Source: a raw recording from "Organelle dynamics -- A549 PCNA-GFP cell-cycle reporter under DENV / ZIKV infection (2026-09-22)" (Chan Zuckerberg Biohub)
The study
Live A549 human lung adenocarcinoma cells, endogenously tagged with PCNA-GFP, were left uninfected (well C2) or infected at MOI 5 with dengue virus (C3) or Zika virus (C4), with 28 fields per condition. Cells were seeded at 70,000 per well and imaged in 3D on the mantis label-free and light-sheet microscope. The collection pairs a cell-cycle reporter with label-free imaging across infection conditions.

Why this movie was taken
It is one Zika field (well C4) of that set, not chosen for what it shows. Left: PCNA-GFP fluorescence in white, a reporter of DNA replication foci in S phase. Right: label-free phase of the same field, one plane. There are 91 frames, 30 min apart, from 3 h to 48 h after infection; 0.227 µm per pixel. No channel reports which cells are infected. The fluorescence is a projection that may not span the full cell depth, shown with gamma 0.55 and fixed contrast; the brightest parts can saturate. Bleaching, drift and focus are uncorrected. Fields of one well can overlap, so they are not independent replicates.

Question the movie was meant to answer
Over this period after adding Zika virus, what happens, if anything, to the PCNA signal, cell-cycle progression and appearance of the cells, and does it differ from uninfected or dengue fields?

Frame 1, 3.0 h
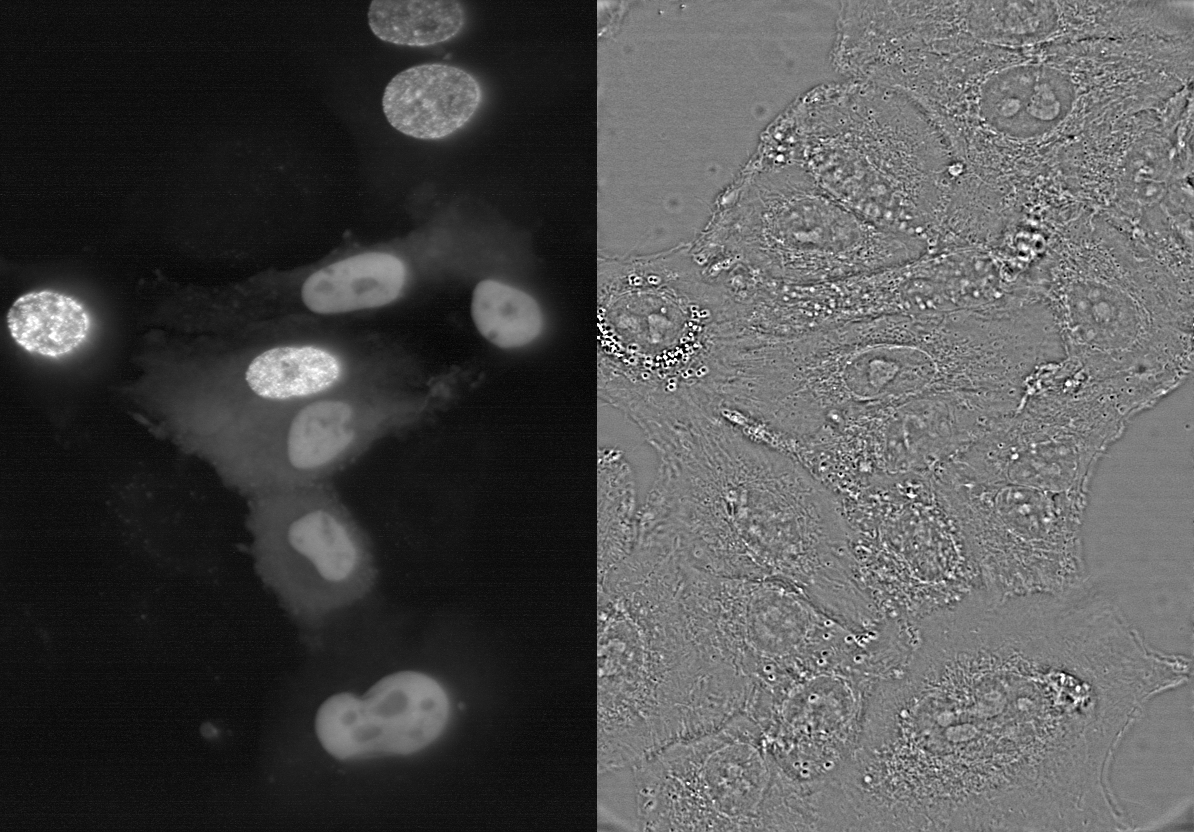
These are A549 lung epithelial-like cancer cells, spread as a flat, patchy sheet. Their PCNA-GFP reports DNA replication: PCNA is the sliding clamp that holds polymerases on DNA, so it gathers into foci at active replication sites in S phase and is diffuse in the nucleoplasm in G1 and G2.

Four labelled nuclei are replicating now. The two at the upper edge carry fine foci; the leftmost and a central nucleus are brighter, and the leftmost has coarser clusters, perhaps a later stage of S. Five others have smooth signal that leaves the nucleoli dark, so they are in G1 or G2, which one frame cannot separate. The cells are therefore cycling asynchronously. Phase shows several further nuclei with little or no GFP, so the reporter follows only part of the population.

Zika virus replicates its RNA on remodelled ER membranes in the cytoplasm, and in other work it can disturb cycling and vacuolate or kill cells. At 3 h, entry and first translation are probably under way, but no infection is visible here. Cells are attached and spread, with intact nuclei; the refractile granules ringing the leftmost nucleus, probably lipid droplets or vesicles, are a baseline feature, not evidence of infection.

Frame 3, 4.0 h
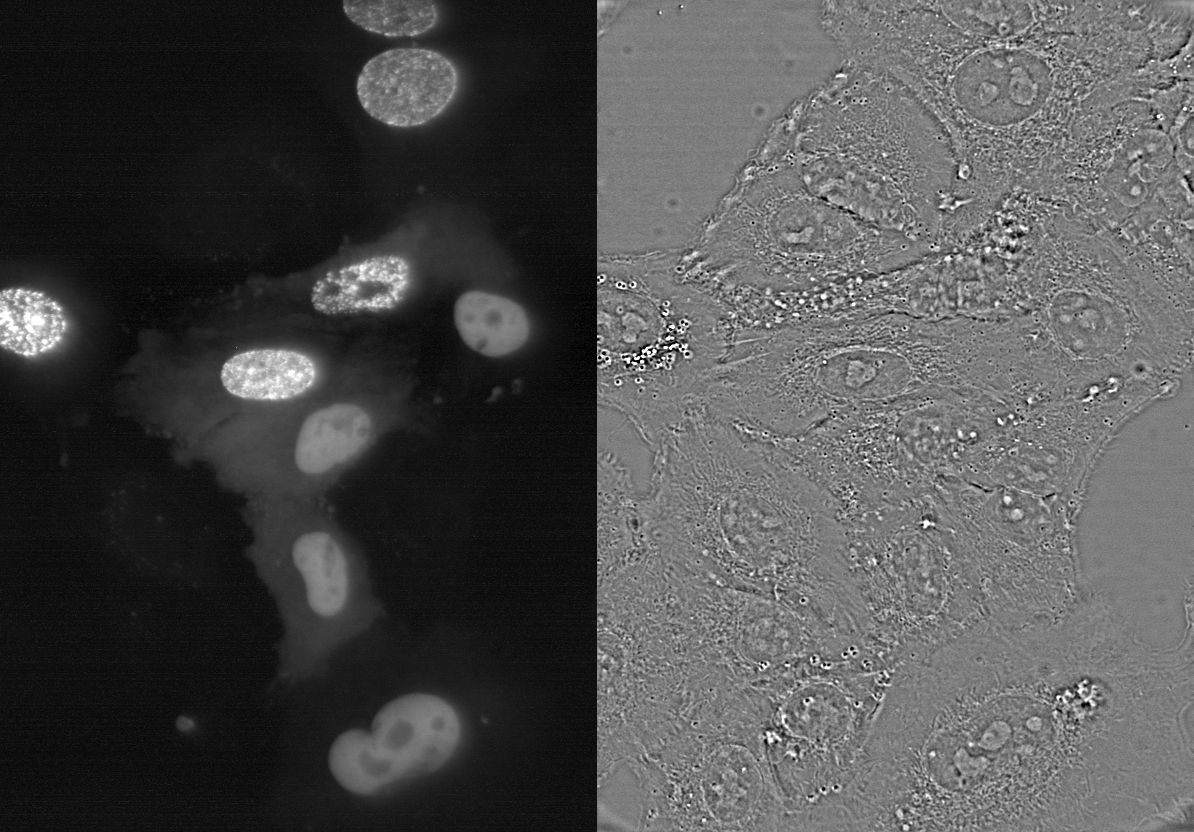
The upper-central nucleus enters S phase. Its PCNA is smooth at 3.0 and 3.5 h, then gathers by 4.0 h into discrete foci around dark nucleoli, with dimmer nucleoplasm between them. The switch takes no more than about 30 min, which fits many origins firing together and the clamp loader RFC moving soluble PCNA onto DNA. The smooth-to-focal change makes this cell most likely G1 at 3 h, settling the G1/G2 ambiguity for this one nucleus; PCNA recruitment to DNA damage is a less likely alternative.

The other four replicating nuclei keep their foci, as expected since S phase usually lasts many hours. The remaining four nuclei stay diffuse, so their phase is still open. The labelled cell below the centre pushes a protrusion downward, showing ordinary motility.

Zika exposure has therefore not blocked S-phase entry in this cell, though it was probably committed to replicate early on, and its infection status is unknown. Phase shows no rounding, new vacuolation or death.

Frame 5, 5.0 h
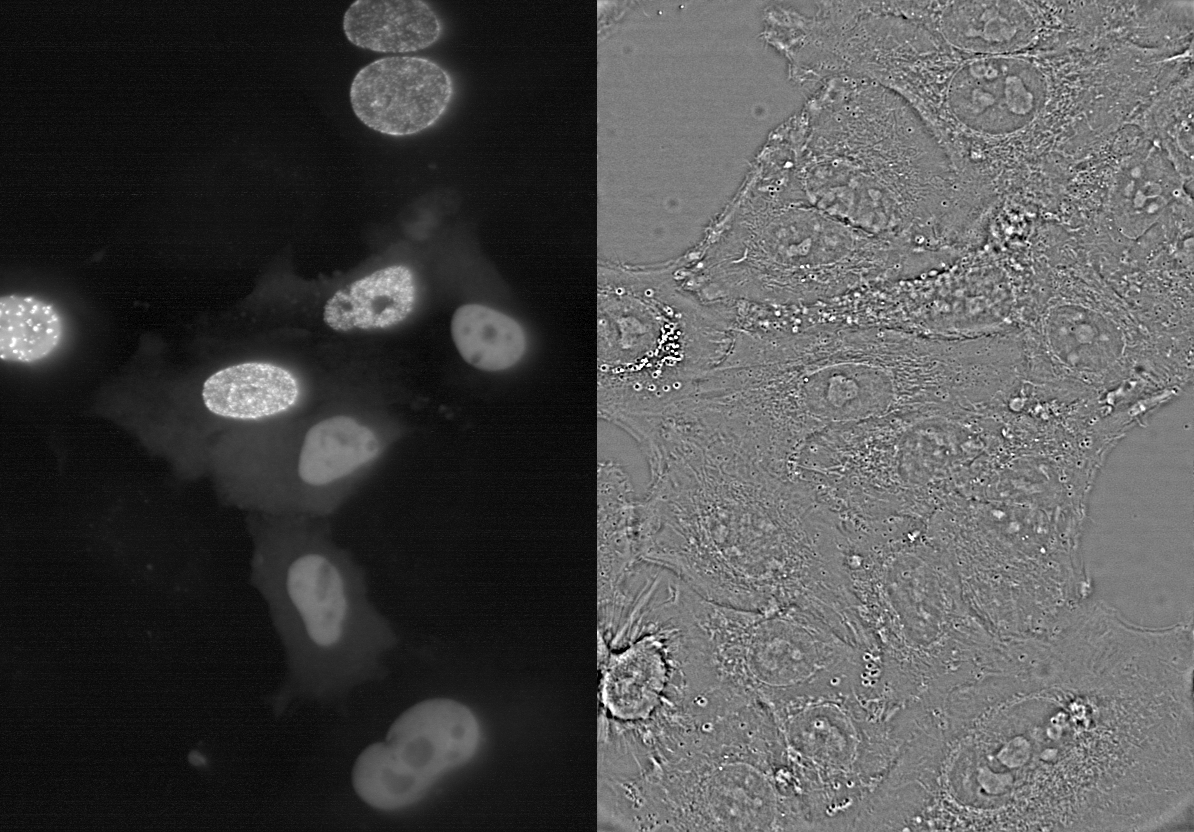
The leftmost cell moves into late S phase. Its PCNA was packed into crowded, coarse clusters at 4.0 and 4.5 h, but by 5.0 h it sits in fewer, well-separated bright foci over a much more even nucleoplasm. This fits most replication sites finishing and unloading their clamps into the soluble pool, while the remaining foci probably copy late-replicating heterochromatin. It strengthens the earlier guess that this cell was further along than the others.

The upper-central cell stays in S phase, so its focal switch was not a brief flicker; its foci now look finer and denser, as expected early in S. The central and two upper-edge cells also keep replicating, and the four smooth nuclei remain unresolved.

An unlabelled cell at the lower left rounds up between 4.5 and 5.0 h, leaving radial retraction fibres attached to the substrate. It is probably entering mitosis, but detachment or early death is possible because no chromosomes are resolved. Nothing here points specifically to Zika.

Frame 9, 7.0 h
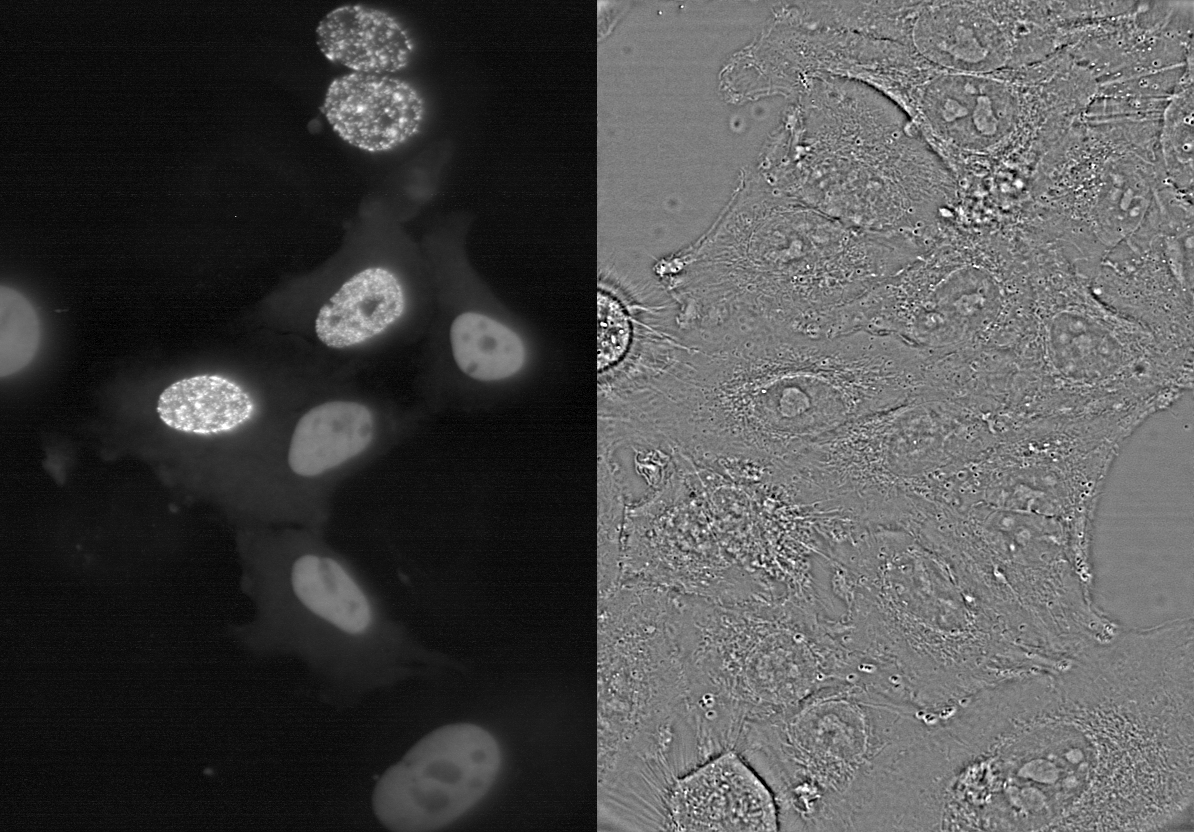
The leftmost cell finishes S phase and reaches mitosis. Its late-replication foci are gone by 5.5 h, leaving bright, smooth PCNA around dark nucleoli, as expected when the last clamps are unloaded at G2 entry. This state lasts through 6.5 h; by 7.0 h the cell has rounded up on retraction fibres, and its dimmer PCNA fills the rounded body with no nucleoli visible. The nuclear envelope has probably broken down, diluting soluble PCNA into the cytoplasm, after a G2 of only about 1.5 h. Chromosomes are unresolved, and the cell is partly outside the field.

The two upper-edge nuclei move deeper into S: their fine foci become coarser and brighter over darker nucleoplasm, probably as replication shifts to later-firing domains. The central and upper-central cells keep replicating; four nuclei stay smooth.

A barely labelled cell toward the lower left, densely textured at 6.0 h, becomes two adjoining bodies on retraction fibres at 6.5 h and respreads by 7.0 h, most likely a quick mitosis. The unlabelled cell rounded at 5.0 h is no longer rounded at 5.5 h, so its mitosis is unconfirmed; another contracts at the lower edge at 7.0 h. Nothing indicates a Zika-induced arrest yet.

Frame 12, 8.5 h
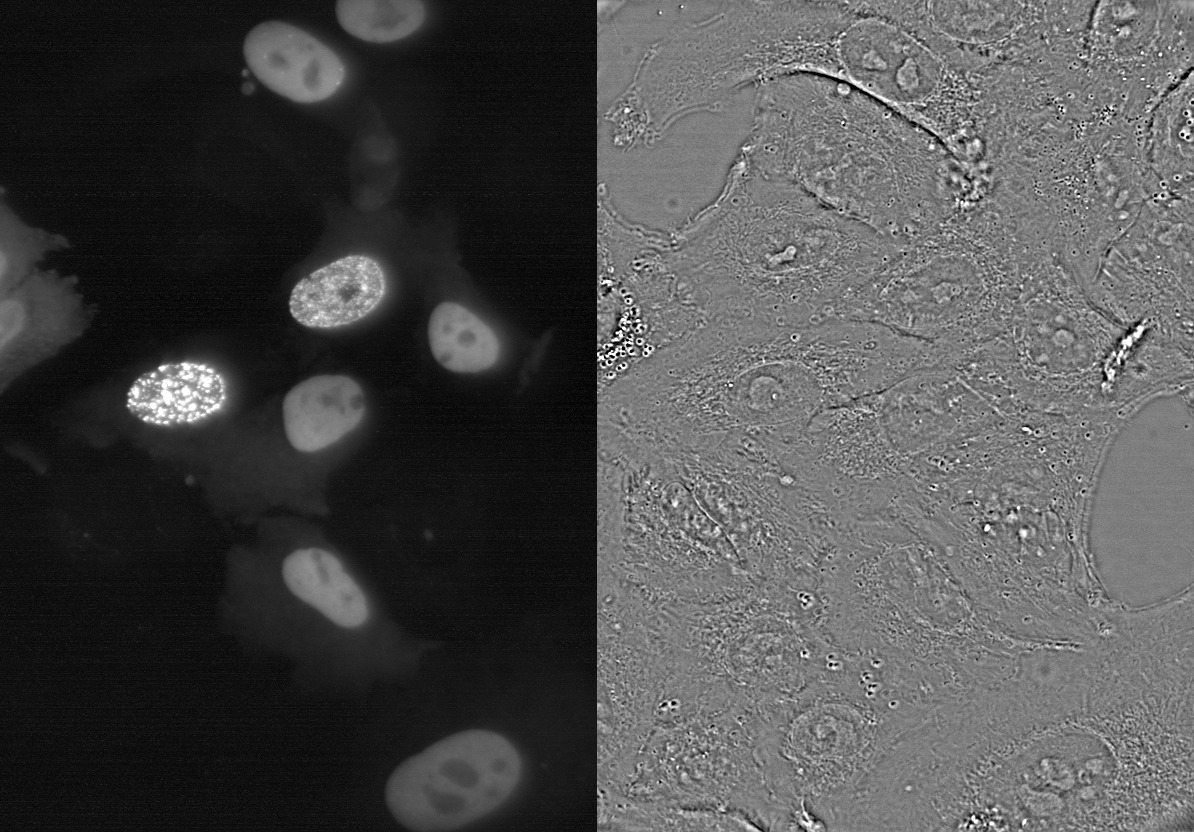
The leftmost cell completes division. Its rounded body reattaches by 7.5 h, and by 8.0 h two adjoining daughters are distinguishable, each with a nucleus gathering PCNA again while much remains in the cytoplasm. This confirms the mitosis inferred at 7.0 h. Nuclear envelopes have probably re-formed and are re-importing PCNA, and knobbly margins suggest the daughters are still respreading.

The two upper-edge cells finish S phase about 30 min apart. The uppermost keeps only sparse foci at 7.5 h and is smooth by 8.0 h; its neighbour follows, leaving at most a few tiny spots at 8.5 h. Clamp unloading at the last replication sites places both in G2. Their close timing could mean they are sisters.

The central cell advances into mid-to-late S, its PCNA gathering into larger, brighter clusters, while the upper-central cell keeps finer foci. Four nuclei remain smooth. At least these cells replicate and divide without a visible Zika block, though their infection status is unknown.

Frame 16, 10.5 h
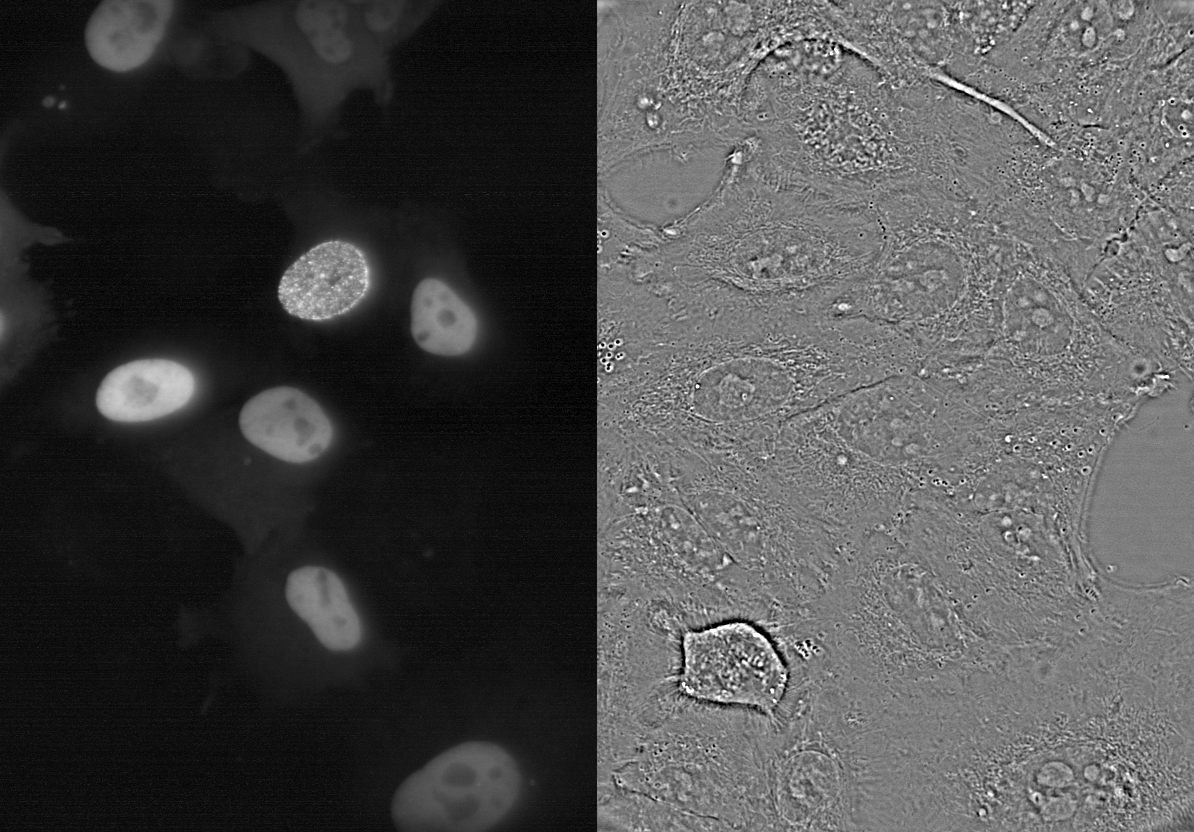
The central cell finishes replicating. Its PCNA clusters thin to fewer, well-separated large foci by 9.0 h, then give way to bright, nearly even nucleoplasm by 9.5 h; the last tiny spots are gone by 10.5 h. As in the leftmost cell, PCNA is probably unloaded as the final, likely heterochromatic, domains are copied, so this cell is now in G2.

The uppermost cell goes from G2 into mitosis by 9.0 h, rounding as its PCNA becomes dim and diffuse. By 9.5 h it is respreading, and by 10.5 h two faint nuclei lie in signal-filled cytoplasm, probably daughters re-importing PCNA. Its neighbour remains smooth, so the near-synchronous pair has separated in G2.

The upper-central cell is still in S about 6.5 h after entry. Four other nuclei remain diffuse. A lower-left unlabelled cell contracts onto retraction fibres at 10.5 h, perhaps entering mitosis, though stress or detachment is possible. No Zika-specific effect is evident.

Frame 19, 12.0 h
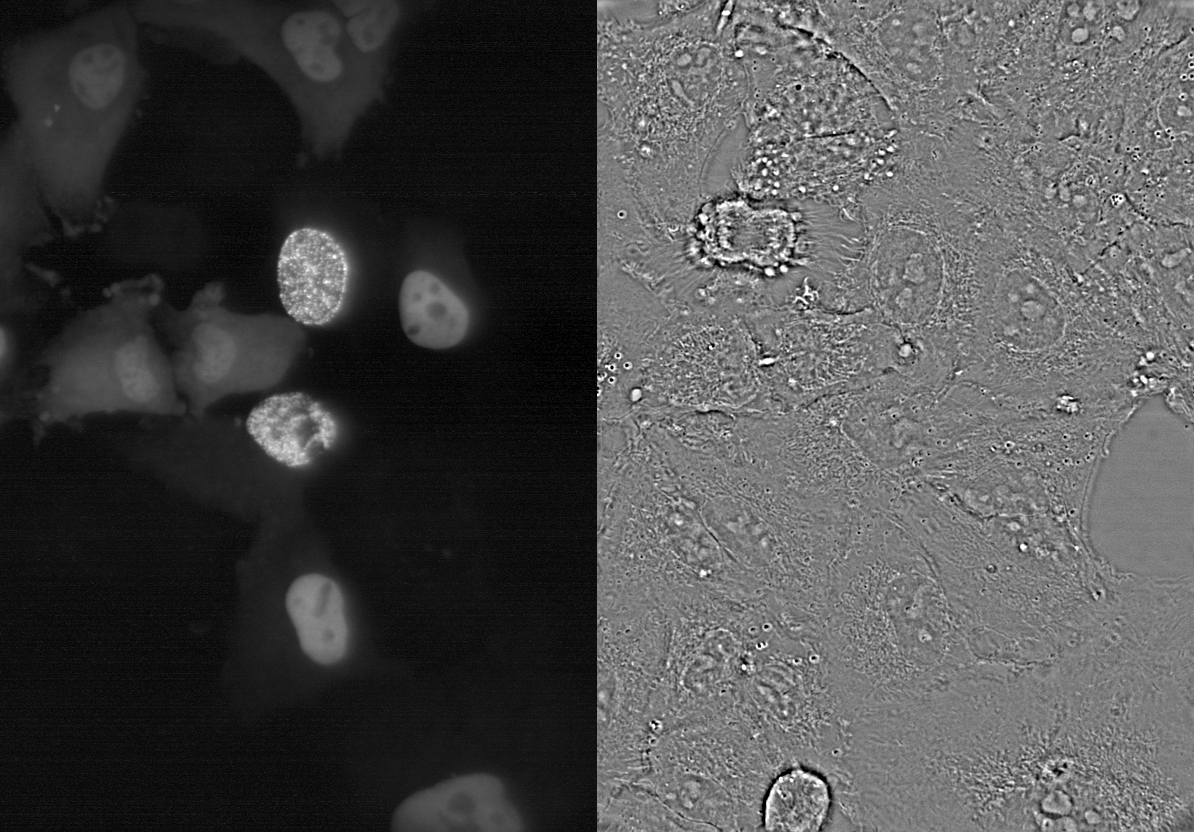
The central cell passes from G2 through mitosis. Its PCNA is still nuclear at 11.0 h; by 11.5 h envelope breakdown has spread it through the rounded cell. A faint midline band that excludes PCNA coincides with a chromosome plate in phase, the clearest metaphase so far. By 12.0 h two daughters are respreading and re-importing PCNA, so this cell cleared the spindle checkpoint promptly.

The G2 neighbour at the upper edge also rounds and disperses its PCNA at 11.0 h, then respreads; a daughter-like nucleus is refilling by 12.0 h. The unlabelled lower-left cell becomes two cells at 11.0 h, confirming its suspected mitosis. By 12.0 h another unlabelled cell above the new daughters rounds with two chromosome-like bands, probably anaphase.

The smooth nucleus beside the central cell gathers foci by 11.0 h, so it was most likely in G1 and has entered S. The upper-central cell is still replicating after about 8 h; three nuclei remain smooth. Entry into S and mitosis both continue, with no evident Zika arrest.

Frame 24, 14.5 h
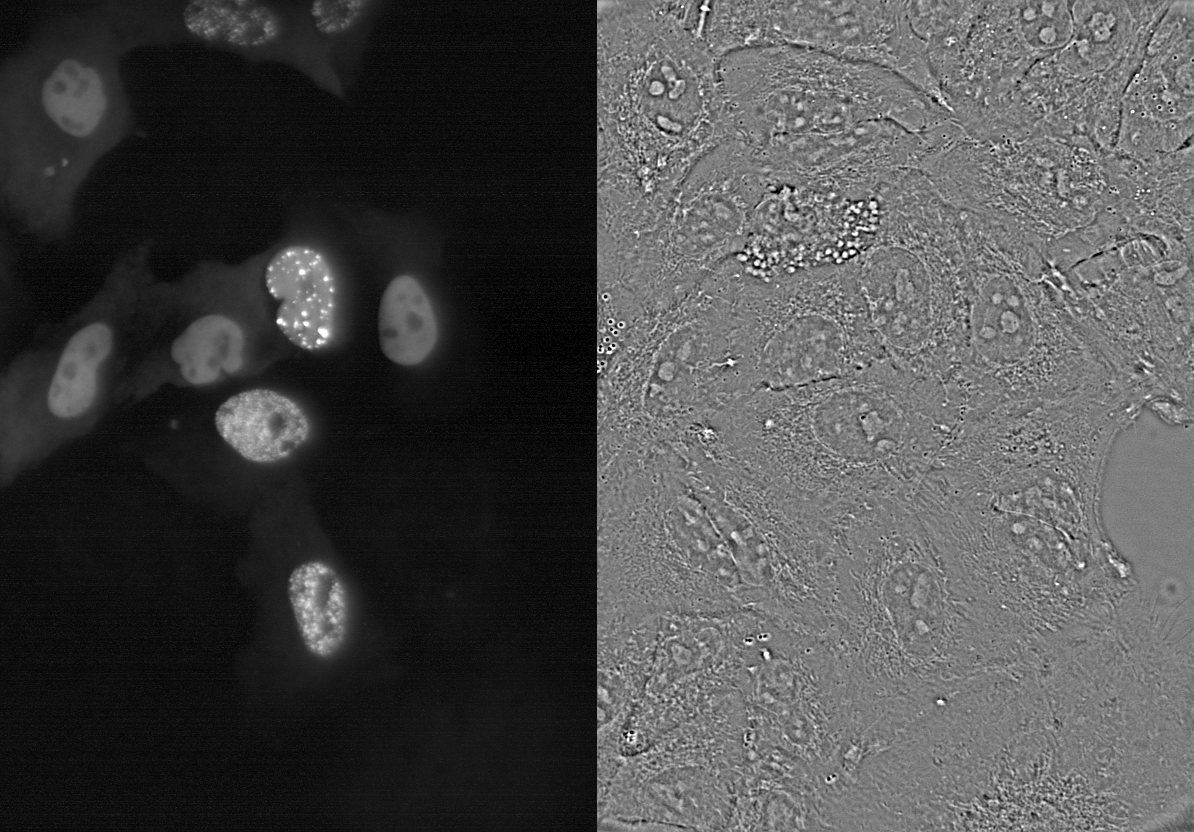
The upper-central cell reaches late S phase after about 10.5 h of replication. Its fine PCNA foci coarsen from 12.5 h, then by 14.5 h thin to scattered bright spots over even nucleoplasm, as most clamps unload and probably only late-replicating heterochromatin remains.

The smooth nucleus below the centre gathers foci between 14.0 and 14.5 h, so it was most likely in G1 since 3 h. Two adjoining upper-edge nuclei become focal at the same time. They are probably the sisters born near 9 h, which would give a G1 of only about 5 h and a similar S-entry time. The nucleus that entered S by 11.0 h is still replicating.

The central cell's daughters finish re-importing PCNA and are smooth, in G1. The unlabelled anaphase cell yields two respreading daughters, one ringed with refractile granules. One smooth nucleus leaves the field; the one to the right of the upper-central cell stays smooth, its phase unresolved. S entry well into Zika exposure argues against a field-wide G1/S block.

